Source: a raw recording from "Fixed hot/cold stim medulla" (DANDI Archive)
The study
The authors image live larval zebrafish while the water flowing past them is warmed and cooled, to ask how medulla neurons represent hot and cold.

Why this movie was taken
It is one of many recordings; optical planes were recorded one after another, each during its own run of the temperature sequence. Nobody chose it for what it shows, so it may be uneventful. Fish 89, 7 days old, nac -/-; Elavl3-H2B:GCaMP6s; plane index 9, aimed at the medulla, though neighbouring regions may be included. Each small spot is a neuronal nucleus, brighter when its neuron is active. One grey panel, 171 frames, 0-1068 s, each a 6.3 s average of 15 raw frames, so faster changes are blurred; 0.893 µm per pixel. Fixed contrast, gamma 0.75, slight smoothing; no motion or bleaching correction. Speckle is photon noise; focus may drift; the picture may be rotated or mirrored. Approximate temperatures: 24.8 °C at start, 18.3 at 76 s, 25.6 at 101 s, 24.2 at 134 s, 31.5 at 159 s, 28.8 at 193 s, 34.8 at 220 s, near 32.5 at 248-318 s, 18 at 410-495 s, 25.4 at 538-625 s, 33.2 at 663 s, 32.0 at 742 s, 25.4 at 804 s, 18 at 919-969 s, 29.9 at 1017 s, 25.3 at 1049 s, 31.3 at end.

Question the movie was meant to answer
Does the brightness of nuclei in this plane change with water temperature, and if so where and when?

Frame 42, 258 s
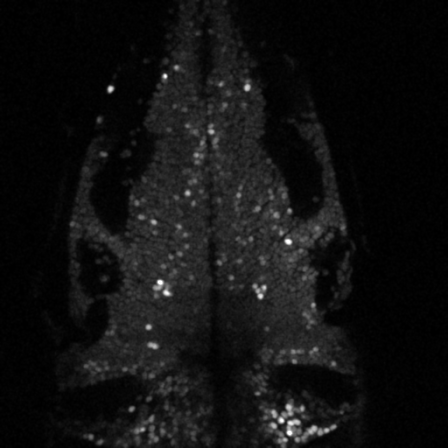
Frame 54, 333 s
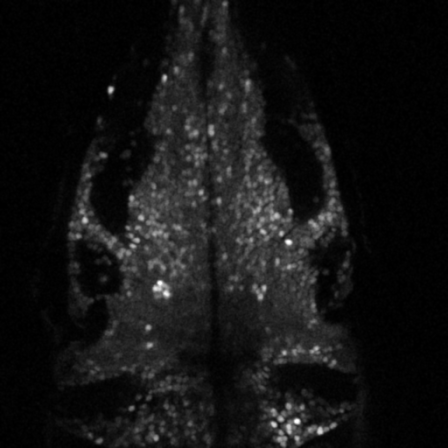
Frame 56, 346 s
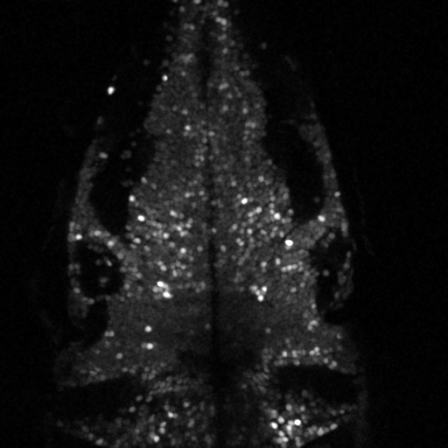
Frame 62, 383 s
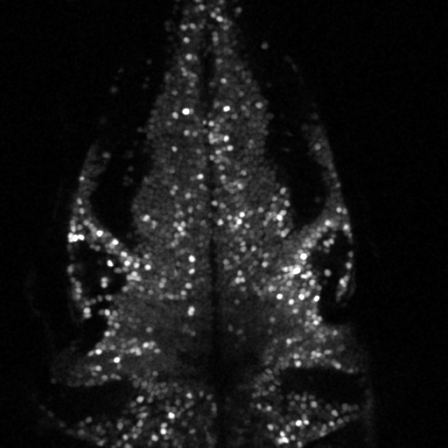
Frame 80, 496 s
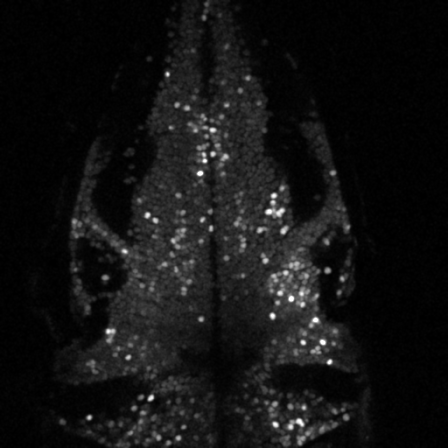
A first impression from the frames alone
Heat clusters show strong history dependence: dark at about 25-31 °C before sustained heat, bright at similar temperatures after it. Seen: the V-shaped cluster and its mirror partner are dim at 182 s and 666 s although the water is already hot. They are bright at 239-346 s and still bright at 364 s, when interpolation puts the water near 25 °C. They rise again from 697 s and remain bright at 779-798 s, at about 28-26 °C. At 578-609 s, also 25 °C but after cold, they are dark. In the same plane the cold patch loses roughly half its signal per 6 s frame on rewarming (986 s note), so slow nuclear calcium alone is a strained explanation for tens of seconds of persistence. Inference: these cells may integrate heat and hold a short thermal memory, through recurrent excitation, slow neuromodulation or lagging tissue temperature.

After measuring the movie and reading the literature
Some fish brain cells follow recent heat slowly
In one larval zebrafish, a few percent of detected hindbrain neurons turned on only after roughly half a minute to a minute and a half of hot water and stayed on after it cooled to 25-28 °C, while most cold-sensitive neurons in the same pictures followed the water with little delay.

Stated limits first: heat pulses of varied length, head temperature, tail and heart were not recorded, so cause is untested; the effect is established in one fish only; and a recurrent memory, part of the first reader's suggestion, came out against in most cells.

What is seen is that a few hindbrain neurons do not report how warm the water is now but how warm it has been. The mirror-placed clusters are real nuclei. The right one is near baseline at 29-32 °C on the way up and still so at 33.2 °C (665 s). Clean cluster nuclei turn on about 237 s and 722 s and halve only at 379 s and 820 s, so they stay bright through 28-25 °C; at 25.4 °C after cold they are silent. Two left nuclei also fire briefly earlier.

The preparation moves with temperature, yet the cell-free texture matches between dark and bright frames as well as among bright frames. The same cells lose a brief transient within two or three 6 s frames, whereas static tuning would need an 82 s decay and still fits worse than a 79 s lag (78% versus 95% of variance). Averaging over 6 s cannot produce such lags. Nor is the head simply slow: 131 of 144 cold nuclei follow the water with a fitted lag of 10 s or less.

The same fish shows it in three planes: 15 of 493, 15 of 486 and 9 of 505 nuclei. Cells picked on the first half only stayed bright after the second heat in 14 of 18, 16 of 18 and 9 of 11, against base rates of 43, 29 and 28% of all nuclei. Against breadth: 4 of 6 fast-heat cells in the main plane did so too; two other fish gave only 3 of 4 and 5 of 6 candidates; plane 0 had none by the full fit; and a correlation count did not beat its shifted control.

The best account is slow heat integration over about a minute. Quicker onset after pre-warming fits this. A hysteretic unit fits the mean of three cluster nuclei better but beats the simple lag in only 3 of 39 nuclei and loses in 32 (coarse grid). That the cells relay a slow bodily or arousal effect of heat remains open.

No paper accompanies the record, and ten searches found no match, although the collection lacks key zebrafish heat papers. The nearest paper opened is the zebrafish oculomotor integrator (PMC6936144): persistent hindbrain activity, but for eye position. What may be new is the thermal counterpart.

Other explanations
1) Focal drift: real and temperature-linked. Against: cell-free texture of dark frames matches bright frames (30-39 C=0.80; 110-39 0.78; 133-128 0.82; 98-41 0.75) as well as bright frames match each other (median 0.73); three planes agree. 4%.
2) Slow indicator: brief events in the same cells fall to near baseline in 2-3 frames. 2%.
3) Lagging tissue temperature: most cold cells show no such lag and one heat cell fits 10 s (y286,x231). A lag confined to the heat-sensing site is not excluded. 7%.
4) Slow bodily variable (metabolism, oxygen, heart or gill activity) or heat-driven arousal/swim state: compatible with everything measured, not testable here. About 30%.
5) Recurrent hysteresis: better for the mean of three cluster nuclei (BIC -903 vs -872), worse for a second set (-764 vs -824). Per nucleus, on a coarse parameter grid, it wins (by >10 BIC) in 3 of 39 and loses in 32 of 39. Disfavoured, though the coarse grid may penalise it.
6) Tuning to cooling near 27 °C: several cells peak during cooling, but 37 of 39 are quiet (<0.15 of maximum) in the cooling at 105-134 and 865-905 s (2 of 9 in plane 12 are not), and cluster cells are near plateau at constant 32.5 °C. At most a contribution.

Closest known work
PMC6936144 (opened in part): nearest. Zebrafish hindbrain oculomotor integrator, persistent activity as short-term memory of eye position, with evidence for feed-forward organisation. Same: region and persistence/integration. Differs: eye velocity, not heat. PMC8139836 (opened in part): C. elegans, motor feedback to a thermosensory interneuron sustains activity across thermal fluctuations. Same: thermal persistence. Differs: animal, and it depends on motor state, untested here. PMC10624821 (abstract only): fly second-order thermosensory neurons with fast ON responses to change; opposite dynamics. PMC8456632 (abstract only): water temperature alters larval zebrafish exploration; behaviour. From memory, untested: work on heat-evoked swimming in larval zebrafish described slow heat-ON hindbrain cells; the id I tried was not in the open collection. What is left as possibly new: minute-scale heat integration with persistence at 25-28 °C in a small bilateral set of hindbrain nuclei.

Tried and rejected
Drift/focus (texture matching); saturation (0.01-0.02% of pixels at frames 42 and 125); bleaching (local background 0.044-0.058); indicator decay; a common thermal lag (cold-cell fits). Averaging of 15 raw frames blurs by about 6 s and cannot make lags of 30-80 s; fixed contrast and single-plane imaging involve no projection or excerpting; smoothing is sub-nuclear. Correlation counts with the cluster trace were not decisive: 18, 17 and 16 cells against circular-shift maxima of 23, 31 and 20, because shifted templates align with other stimulus-driven classes. The earlier second-half prediction (median r 0.86-0.87) was on cells chosen from the whole recording, so it is superseded by a check. First registration and model scripts failed.

